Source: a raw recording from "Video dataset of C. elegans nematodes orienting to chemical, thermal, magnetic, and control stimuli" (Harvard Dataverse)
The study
The authors filmed groups of wild-type C. elegans in chemical, thermal or magnetic stimuli and in controls, to compare their migration strategies; the collection has one movie per assay.

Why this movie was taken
It is a control for the magnetic assays. Coils carry the current used for a 0.65 gauss field, but antiparallel, leaving no net field, only any heat or electrical disturbance. Nominally 20-30 day-1 adult N2 worms were placed in a droplet at the centre of a 10 cm square of agar; they can crawl away only once it is absorbed, at an unrecorded time. Single greyscale USB-microscope view, no fluorescent marker: worms are small bright curves that merge when clumped and may leave or re-enter. 360 frames, 5 s apart, about 30 min (inferred; no timestamps). About 56 µm/pixel, central ~36 mm only (inferred). Body undulations are not resolved. Background subtraction and dimming leave dark halos around clumps and dim worms that hardly move. Fixed rings, dark dots or crosses are taken to be plate features, reflections or pen marks. Assays were randomly rotated.

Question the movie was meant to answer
With coil current but no net magnetic field, how do worms move from the centre, and do they favour any direction?

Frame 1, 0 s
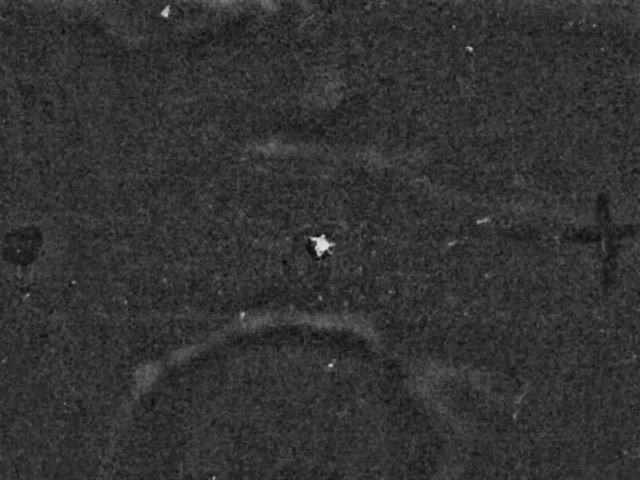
Day-1 adult hermaphrodites, nominally 20-30, are still packed together at the release point, so dispersal has barely begun. Their merged bodies form one mass about 1.5 mm across, little more than an adult's length, with short projections that are probably heads or tails; animals in the clump cannot be counted. Surface tension in the droplet probably holds them there, though mutual contact could also keep them clumped; this frame cannot show whether the liquid has been absorbed.

On agar, C. elegans crawls by alternately contracting dorsal and ventral body-wall muscles, driven by motor neurons along the nerve cord. Known behaviour combines forward runs with reversals and sharp omega turns. Sensory neurons in the head bias turn frequency and run curvature, so worms climb or avoid gradients. AFD neurons sense temperature and have been proposed to sense magnetic fields [PMC4525075], though this is disputed [PMC5898907].

Here antiparallel currents cancel the field, leaving possible heat or electrical disturbance. Without a directional cue, worms should spread outward with no shared heading; a consistent bias would point to some non-magnetic influence. A few worm-sized bright marks lie away from the clump, including a short streak toward the cross-shaped mark, and may be early leavers. Only movement will separate them from debris.

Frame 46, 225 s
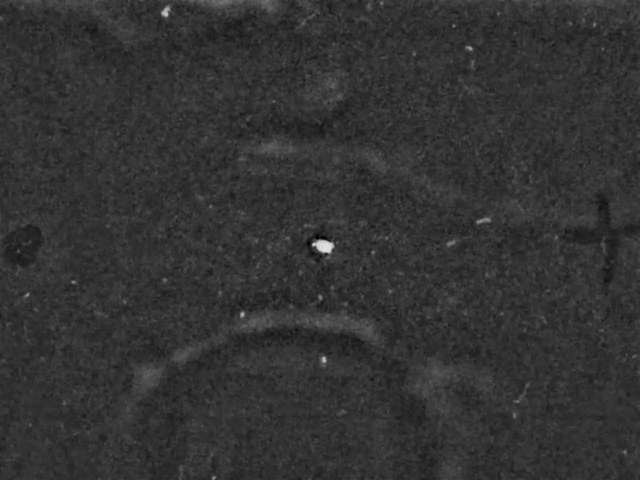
The worms are active but still held at the release point, so dispersal has not begun. The clump changes outline repeatedly: its spiky edge draws into a compact mass, projections re-form and withdraw again, and it now has one blunt extension. These changes fit bodies bending and sliding past one another, with heads or tails pushing out and being pulled back. Residual liquid is the likely restraint, since its surface tension can overpower a worm's push and gives poor traction for crawling; mutual contact remains possible.

One animal is already outside, beyond the arc below the clump. It lengthens, shortens and shifts back and forth, ending only about half a millimetre from its start. Free adults on agar commonly crawl at 0.1-0.2 mm/s, so it is probably reversing and turning locally rather than running.

The streak toward the cross has not moved, making an early leaver unlikely; debris or an inactive worm fits better. No directional preference can be judged yet.

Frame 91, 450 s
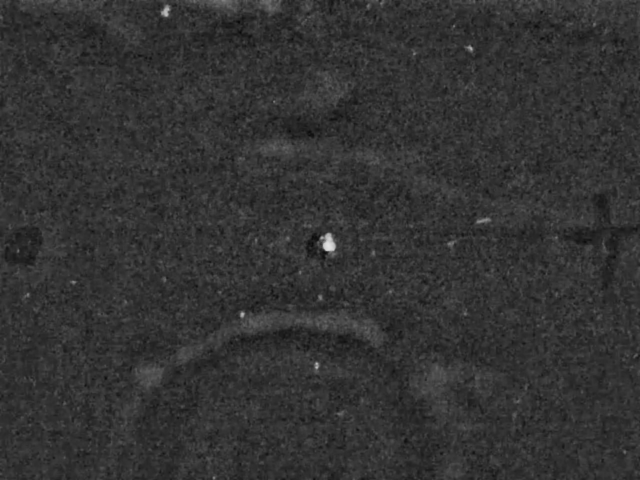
The worms have begun probing outward, but no lasting dispersal follows. One animal separates opposite the cross at about 255 s, curves to roughly 3.3 mm out by 285 s, then crawls back at about 0.2-0.25 mm/s and reaches the clump by 300 s. Another reaches about 2 mm on the cross side at 340 s and is back by 350 s, and a third lies briefly just outside the clump at 405 s. Each is away for well under a minute.

These excursions weaken the idea that all the worms are fixed in one tight mass. A wider liquid film may still surround them and turn or pull them back, but the first worm's curved return, more than three body lengths out, could equally be a voluntary turn.

The clump opens into several partly separate bodies at 375 s, then compacts again, consistent with continued bending and sliding. Its roughly 0.3 mm shift toward the cross is under a body length and, with excursions to opposite sides, shows no shared heading.

The outside worm keeps changing posture yet ends only about 0.5 mm away. It is active but hardly travelling, perhaps turning repeatedly or struggling for traction.

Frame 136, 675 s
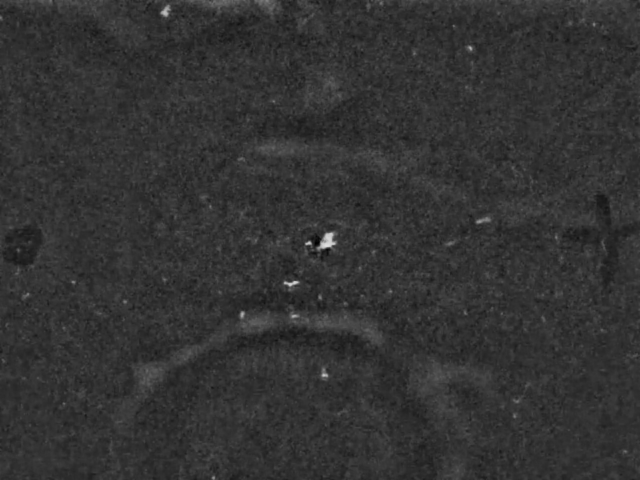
The worms now make longer excursions from the release point, most likely because the liquid restraint is weakening. One animal reaches about 2.7 mm out on the side away from the arc at 565 s; it, or another, then passes on the side opposite the cross and merges with the clump by 600 s. A brief cross-side sortie follows at 615 s, and the group loosens from 635 s.

Two worms leave by different routes. One heads out between the arc and the side opposite the cross at up to 0.2 mm/s, reaching 3.8 mm by 655 s, then slows and lies at the arc, about 4.5 mm out, at 675 s. The other emerges on the cross side at about 655 s but curves round the clump at about 0.2 mm/s, ending 3 mm out. Those speeds are those of vigorous forward crawling on agar, so the liquid has probably thinned enough for bodies to separate and gain traction, though loss of contact between worms could also contribute.

Both end on the arc side, but they left on opposite sides of the clump, so this is no shared heading. The earlier outside worm ends only about 0.6 mm from its 450 s position, so it may be impaired rather than merely turning.

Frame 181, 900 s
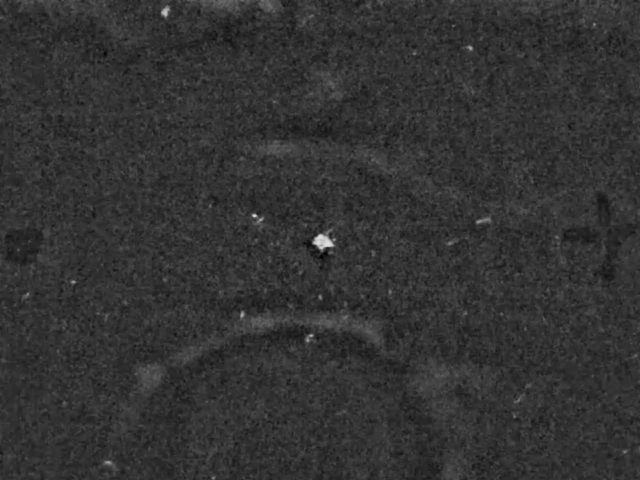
Most worms that leave curve back to the clump, and only one breaks free. Both animals outside at 675 s turn round: one reaches about 4 mm and is beside the clump by 695 s, while the other lingers at the arc until 690 s and then passes close round the clump by 720 s. A cross-side worm 2.7 mm out at 790 s sweeps past the arc side at nearly 0.3 mm/s, reaches about 4.5 mm by 810 s and is beside the clump by 825 s. Such wide, fast curves fit turning during local search better than capture by a liquid edge, though a patchy film could still catch worms close in.

The escapee separates opposite the cross at about 680 s, loiters 2-4.5 mm out for more than a minute, then runs past the arc. It makes little progress near 11 mm from about 810 to 835 s, runs again at about 0.16 mm/s, and ends about 17 mm out, having gained little since 880 s: runs broken by pauses or turns.

Two more worms move out opposite the cross by 890 s. The early outside worm has moved about 2 mm back toward the clump, so it can travel, weakening the idea of impairment. One sustained escape shows no group bias.

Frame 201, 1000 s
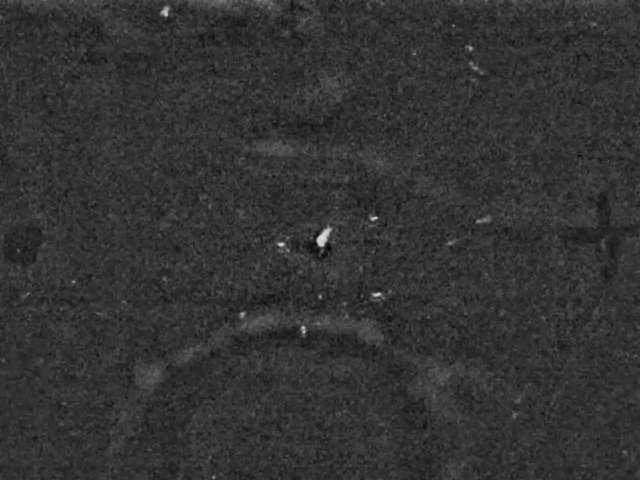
Worms are now leaving the clump faster than they return, which fits a weakening restraint. The group shrinks to a narrow, elongated mass as worms separate on several sides, probably because thinning liquid no longer draws so many bodies together.

One of two animals lying about 4 mm out opposite the cross at 900-905 s makes a fast run. It swings across the side away from the arc, then heads toward the cross, covering roughly 9 mm between 915 and 950 s, about 0.26 mm/s and high for an adult on agar. By 1000 s it is nearly 13 mm out, between the cross and the side away from the arc, but has changed heading without gaining distance since 985 s, suggesting a turn.

The other, probably, curls close round the clump and is about 3 mm out on the cross side by 970 s. It and a new worm on the opposite side then hardly travel, perhaps turning or slowed by leftover film. A further worm, just off the clump at 985 s, reaches about 4 mm out between the arc and the cross, at about 0.2 mm/s.

The 900 s escapee has moved to the edge of view and probably left it by about 915 s, and the early outside worm shifts only 0.5 mm. These varied exits reveal no shared heading.

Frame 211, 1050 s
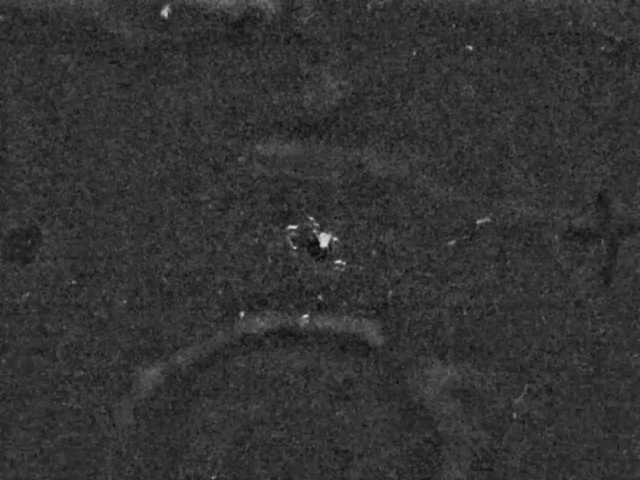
Worms are now coming back to the release point as well as leaving it, so the 1000 s claim that exits outpaced returns was premature. One of the stalled animals, about 3 mm out on the cross side, reaches the clump by 1015 s. The worm near the arc first travels out to about 6 mm, turns between 1015 and 1025 s, then heads back at about 0.2 mm/s to within 1.5 mm of the group. A turn that far out is hard to blame on a liquid edge. Reversal and turning during local search, known in worms recently removed from food, fits better, though cues from the droplet or other worms could guide the return.

Another worm emerges at 1025 s and, with the animal opposite the cross, keeps curving within about 2-3 mm of the clump. The fast runner doubles back briefly, reorients around 1010-1015 s, then resumes at about 0.25 mm/s, reaching roughly 18 mm by 1040 s. Mixed outward and inward runs still show no shared heading.

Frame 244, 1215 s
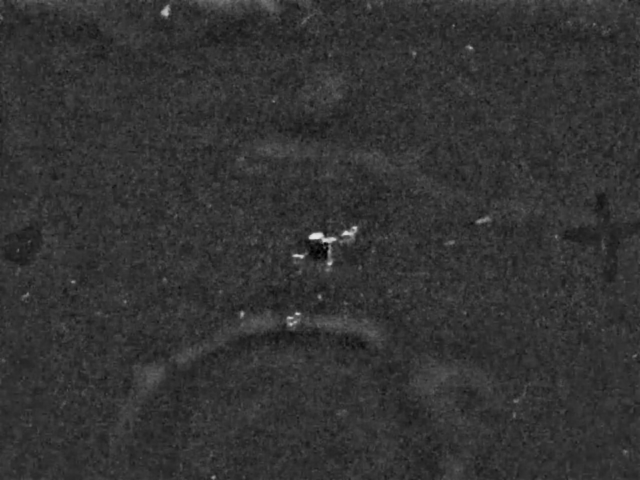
Most worms near the release point are drawn back into the group before it loosens again. Several separate bodies at 1050 s give way to a compact clump by 1080 s with one or two bodies just outside, and none stands apart near it at 1190 s. By 1215 s the mass has opened, with bodies extending or lying 1.5-2 mm out on several sides. N2 carries an npr-1 allele that suppresses aggregation [PMC6522220], so a persistent wet patch probably regathers them more than social attraction does, though local search turns remain possible.

A worm crawls from the clump side to the arc and meets the early outsider there at 1075 s. One of the pair then leaves, and their identities cannot be kept apart. The traveller loops beyond the arc at up to about 0.3 mm/s, reaching about 9 mm from the clump at 1120 s and again at 1190 s, then curves back and joins the worm waiting at the arc by 1215 s. No liquid edge could turn it at 9 mm; repeated reorientation fits better.

The fast runner of 1000-1040 s moves to and fro about 20 mm out until 1125 s and is then lost. Long loops and short returns show no shared heading.

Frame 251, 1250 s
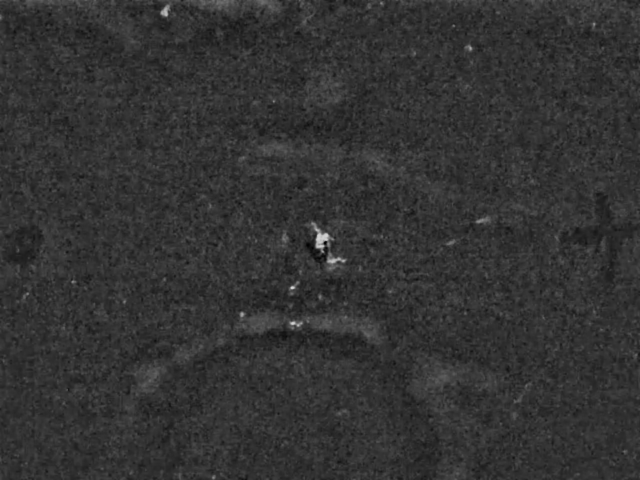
The worms are still trading places around the release point, with some rejoining as others push out, so the loosening at 1215 s has not become general dispersal. Bodies up to about 2 mm out on the cross side stay outside until 1230 s and are gone by 1240 s, probably absorbed into the clump. By 1240 s another worm is about 2 mm out on the side away from the arc; it nears the clump by 1245 s. Both fit a wet patch drawing animals back, though voluntary reversals would look similar.

Two worms move differently. The two animals that met at the arc stay in contact until about 1230 s; one then crawls inward, lying nearly 3 mm from the clump by 1240 s and shifting sideways at under 0.1 mm/s. The other worm holds beside the clump opposite the cross until about 1240 s, then crawls roughly 1 mm away, fading as it goes. Its exit suggests the restraint is passable, perhaps at gaps.

The worm left at the arc alternates between compact and adult-length postures without travelling. The encounter leaves no lasting pair, as expected of weakly social N2, and no shared heading emerges.

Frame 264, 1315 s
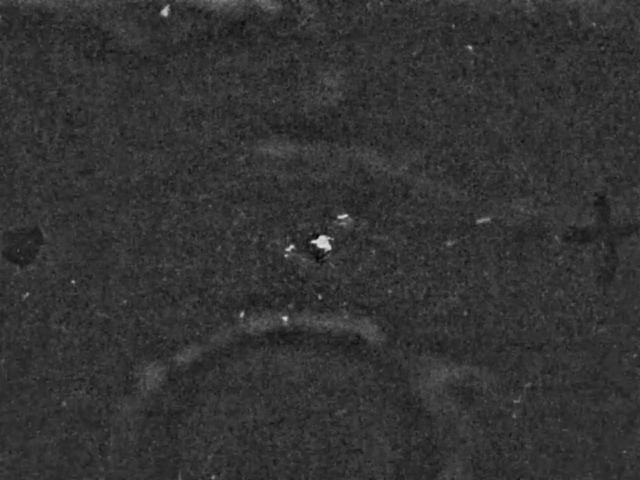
Worms keep testing the surroundings of the release point and coming back, through either a residual film whose edge turns them or their own turns. Opposite the cross, a worm, probably the same one throughout, lies about 2.3 mm out at 1260 s, shifts sideways around the group by 1280 s, and ends about 1.8 mm out. Staying near one radius resembles following a liquid boundary, although local search with repeated turns is also possible. If this is the animal that faded outward at 1250 s, my inference of a passable restraint was premature.

The worm toward the arc behaves differently: it moves out to about 4 mm at 1265 s, then curves back at about 0.2-0.3 mm/s and reaches the clump by about 1280 s. A turn so far out, followed by a direct return, fits search turns better than a liquid edge.

On the cross side, another worm reaches about 3 mm by 1270 s, then retreats at roughly 0.1 mm/s and is near the clump by 1295 s. A new body emerges away from the arc and lies nearly 2 mm out, toward the cross, at 1315 s. The worm at the arc shifts only about 0.7 mm. Excursions on several sides still reveal no shared heading.

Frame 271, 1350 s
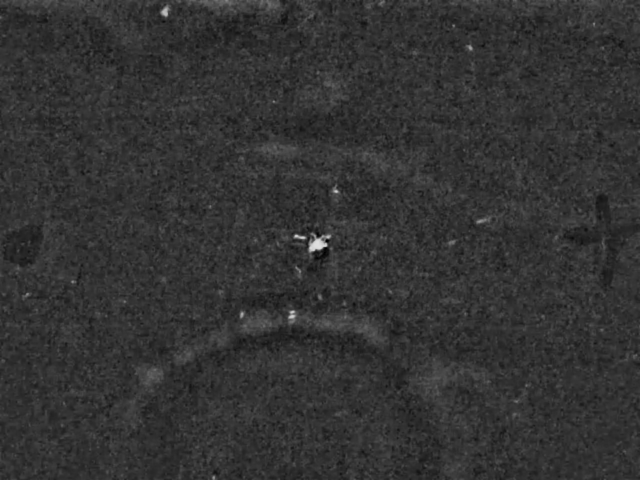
Worms keep turning back toward the release point on one side while one pushes outward on another, so the group remains only partly held. The worm that emerged away from the arc loiters about 2 mm out until 1330 s, then moves outward at roughly 0.13 mm/s until 1345 s. It is about 3.2 mm out at 1350 s, too near to count as an escape.

Opposite the cross, a worm reaches about 2.9 mm by 1330 s. Probably the same animal then returns at about 0.1 mm/s, lying beside the clump by 1350 s. Another body appears there at 1325 s but cannot be followed. Turning at 2.9 mm weakens my 1315 s suggestion that worms trace one fixed liquid boundary; local search reversals or an irregular wet patch fit better.

The clump tightens by 1330 s, then extends several bodies, so its members remain active. The worm at the arc bends and straightens but shifts only about 0.4 mm. No shared heading emerges.

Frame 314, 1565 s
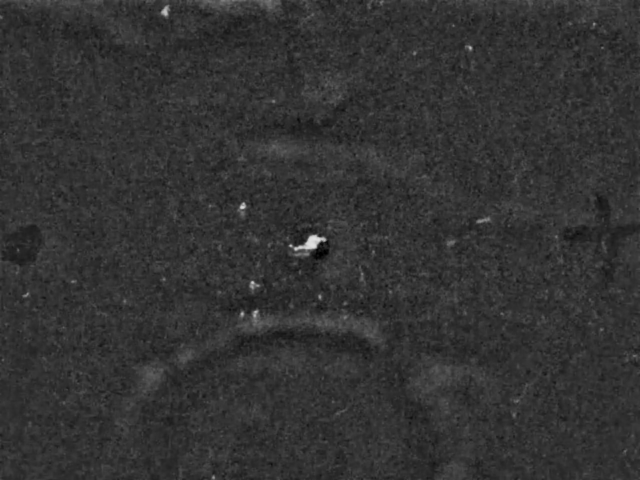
Worms roam farther from the release point but mostly return, so dispersal remains piecemeal. The animal 3.2 mm out at 1350 s is back at the clump by about 1365 s. Opposite the cross, another goes out to about 4 mm at 1385 s and curves back to within about 2 mm by 1410 s.

On the cross side, a worm runs out from about 1475 s, lies nearly 5 mm out at 1495 s, drifts sideways, reaches about 6.5 mm at 1540 s, then turns and crawls back to about 3.4 mm by 1565 s. Curving so far out fits local search better than a liquid edge.

The worm at the arc finally travels, shifting about 1.5 mm sideways between 1420 and 1460 s. A second comes from near the clump by 1490 s; they come within about 0.5 mm at 1530 s, then separate by 1.7 mm, so the encounter produces no lasting clump.

The main group alternately tightens and extends, ending stretched away from the cross, with another worm 4.4 mm out on that side that crawled there from the clump after 1525 s. Earlier excursions toward the cross make this weak evidence of bias.

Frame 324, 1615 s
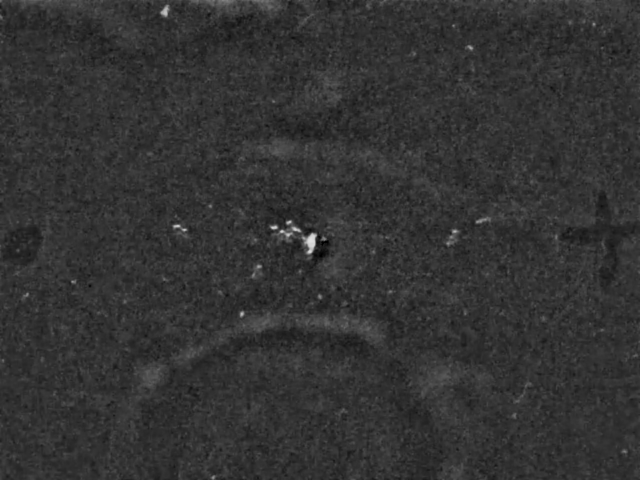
Two worms make outward runs in opposite directions, so the crawling that carries animals away follows no shared heading. On the cross side, the worm that had been returning turns about 3 mm out at 1565-1570 s and runs from about 3.5 mm at 1575 s to 7.3 mm at 1600 s, near 0.15 mm/s, then gains little beside the inactive streak, probably turning or pausing. Return followed by renewed exit fits local search.

Opposite the cross, one worm leaves the group's stretched edge by 1570 s and reaches about 4.5 mm, where it meets another coming from near the arc at 1585-1595 s. One of the pair, which cannot be told, then runs on to about 7.4 mm by 1615 s at about 0.2 mm/s. The other heads back, and so probably does the worm already waiting on that side.

The two worms near the arc have both left it by 1575-1580 s; one of them crawls inward, coming within 2 mm of the group by 1600 s. By 1615 s the clump has narrowed as several bodies, leavers and returners together, lie within about 2.5 mm opposite the cross. This fits weakening restraint, but a shared gap could produce the same lopsided picture, and earlier loosenings reversed.

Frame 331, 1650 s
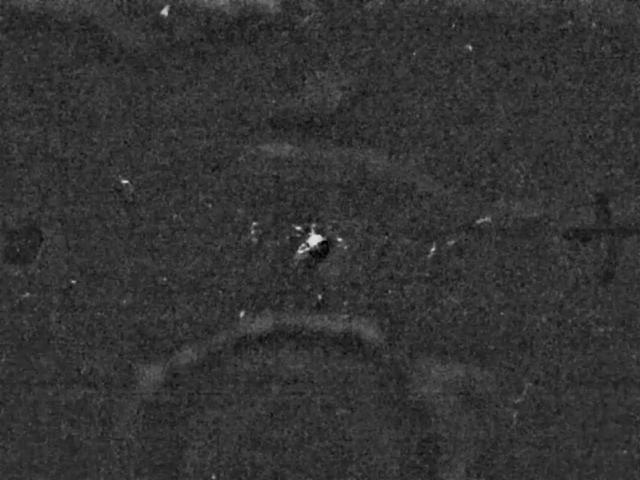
The worms opposite the cross mostly fail to turn their joint exit into dispersal. Several separate from the clump by 1625-1630 s about 2-2.5 mm out, then scatter: at least one remains about 3.4 mm away, while another appears about 2 mm out at 1640 s and crawls back to join the clump by 1650 s. The mass regains a compact core with bodies projecting, so the loosening at 1615 s again did not mark a lasting release. A patchy liquid film could recapture worms, but local search reversals fit equally well. Meanwhile one or two bodies emerge on the cross side.

The two distant runners diverge. The one opposite the cross barely travels until 1630 s, probably pausing or reorienting, then resumes at about 0.18 mm/s on a heading that also carries it away from the arc, reaching 11 mm out. The cross-side runner has turned and come back about 1 mm. Alternating runs and turns, with opposite outcomes, show no shared heading.

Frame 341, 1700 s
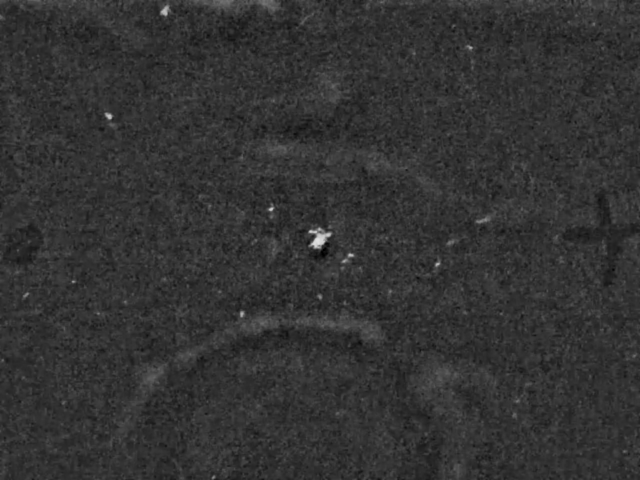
The clump draws its nearest worms back in while others circle or push out, so the group remains only partly held. At 1660 s bodies lie about 2 mm out on several sides. By 1675 s those on the cross side and away from the lower arc no longer stand apart and have probably rejoined. Opposite the cross, at least one worm stays outside, ending about 3.2 mm away.

One worm, opposite the cross at 1675 s, crawls round the arc side of the group and reaches the cross side by 1700 s, keeping within about 1.5-2.5 mm at roughly 0.2 mm/s. This revives the liquid-edge idea that I weakened at 1350 s. Tight local-search curving would look similar.

The far runner opposite the cross travels mostly away from the arc at about 0.12 mm/s until 1675 s, then slows and nearly stops by 1690 s, almost 14 mm out, probably pausing or reorienting. The cross-side runner shuffles near 7 mm. No shared heading emerges.

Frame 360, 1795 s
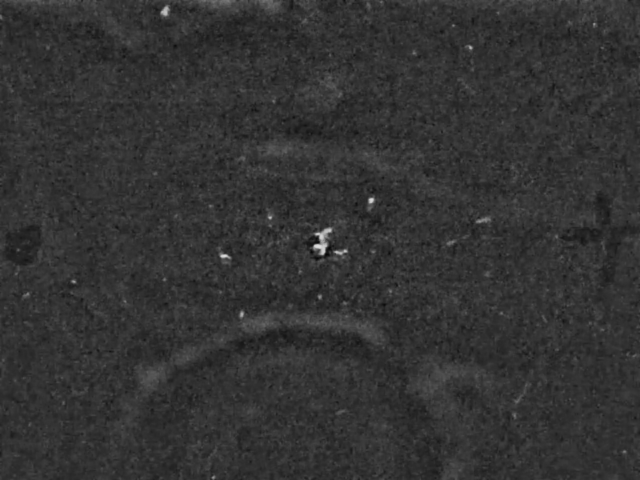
The worms end the assay still searching around the release point, with most excursions curving or doubling back. By 1715 s several have separated opposite the cross, some nearly 4 mm out. One of them reaches about 4.5 mm, swings round the arc side to 3.3 mm by 1780 s, then runs out to 5.4 mm at roughly 0.2 mm/s. On the cross side, a worm 2-3 mm out at 1750 s moves to about 3.7 mm by 1780 s, then stalls. Such varied turning distances weaken the fixed liquid edge I revived at 1700 s and favour local search, perhaps with a patchy film.

The two distant runners end differently. The cross-side one crawls in from about 6 mm after 1730 s and is close to the clump by 1755 s, where it probably rejoins. The one opposite the cross resumes crawling away from the arc, pauses near the edge of view from about 1750 s, then moves on and is still visible about 19 mm out at the end.

The open, branching clump shows that release remains incomplete. One runner returning while the other travels on gives no sign of a shared heading, but so few escapes make this a weak test for bias from coil heat or electrical disturbance.

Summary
C. elegans crawls by alternating dorsal and ventral muscle contractions, combining runs with reversals and turns. Here release from the starting clump, and repeated return to it, limited dispersal. Adults (nominally 20-30, not countable) began packed together (0 s), probably held by liquid surface tension, and kept bending and sliding past one another. Brief excursions began at about 255 s and longer ones by 640 s, but the clump repeatedly regathered. Only three worms travelled beyond 10 mm: one was about 17 mm out at 900 s, another about 20 mm by 1050 s (near 0.25 mm/s) and a third about 19 mm at 1795 s. Most excursions stayed within 2-6 mm and turned back. So did longer ones: from 6 mm at 1025 s, from loops 9 mm out at 1120 and 1190 s, and from nearly 8 mm at 1610 s, back near the clump by 1755 s. This favours local search over a liquid edge alone. At 1795 s a branching clump remained, its footprint over the last minutes no smaller than at the start.

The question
Partly answered. Movement from the centre was slow, piecemeal and usually reversed. The three long escapes shared no heading: one went past the arc on the side opposite the cross (790-900 s), one across the side away from the arc and then toward the cross (900-1050 s), and one opposite the cross and then away from the arc (1600-1795 s). Short excursions were less even: a little over half of sightings 2-5 mm from the clump lay opposite the cross, and few lay directly away from the arc. These are repeated sightings of a few loitering worms, so an uneven wet patch or chance could explain the lean. A weak bias from heat or electrical disturbance cannot be excluded. Three other sham-current movies and one cancelled-field movie also kept a central group to the end, so delayed, incomplete release is not peculiar to this plate.

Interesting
1. Worms 6-9 mm out came back to the clump or to another worm (1050, 1215 and 1755 s). It could be local search, which lasts about 15 min after removal from food [PMC4358340], or attraction to moisture or other worms. The returns are fairly certain, their cause unknown. Releasing single worms, with and without a wet patch, and comparing return rates with simulated random turning would test this.

2. The clump persisted for 30 min although the npr-1 allele of N2 suppresses aggregation [PMC6522220]. Liquid probably holds it, but contact or poor condition could contribute. I am moderately confident in liquid. Imaging the film edge, varying droplet volume and comparing strongly aggregating npr-1 mutants would separate these.

3. Individuals differed: one ran at about 0.25 mm/s, while an early outsider, already free at 0 s, moved only about 3 mm in net terms by 1060 s, after which meetings at the arc mixed its identity with other worms. This could reflect distinct behavioural states or handling injury. Confidence in the contrast is fair, in its cause low. Higher-resolution tracking of posture, and retesting the same worms, would tell.

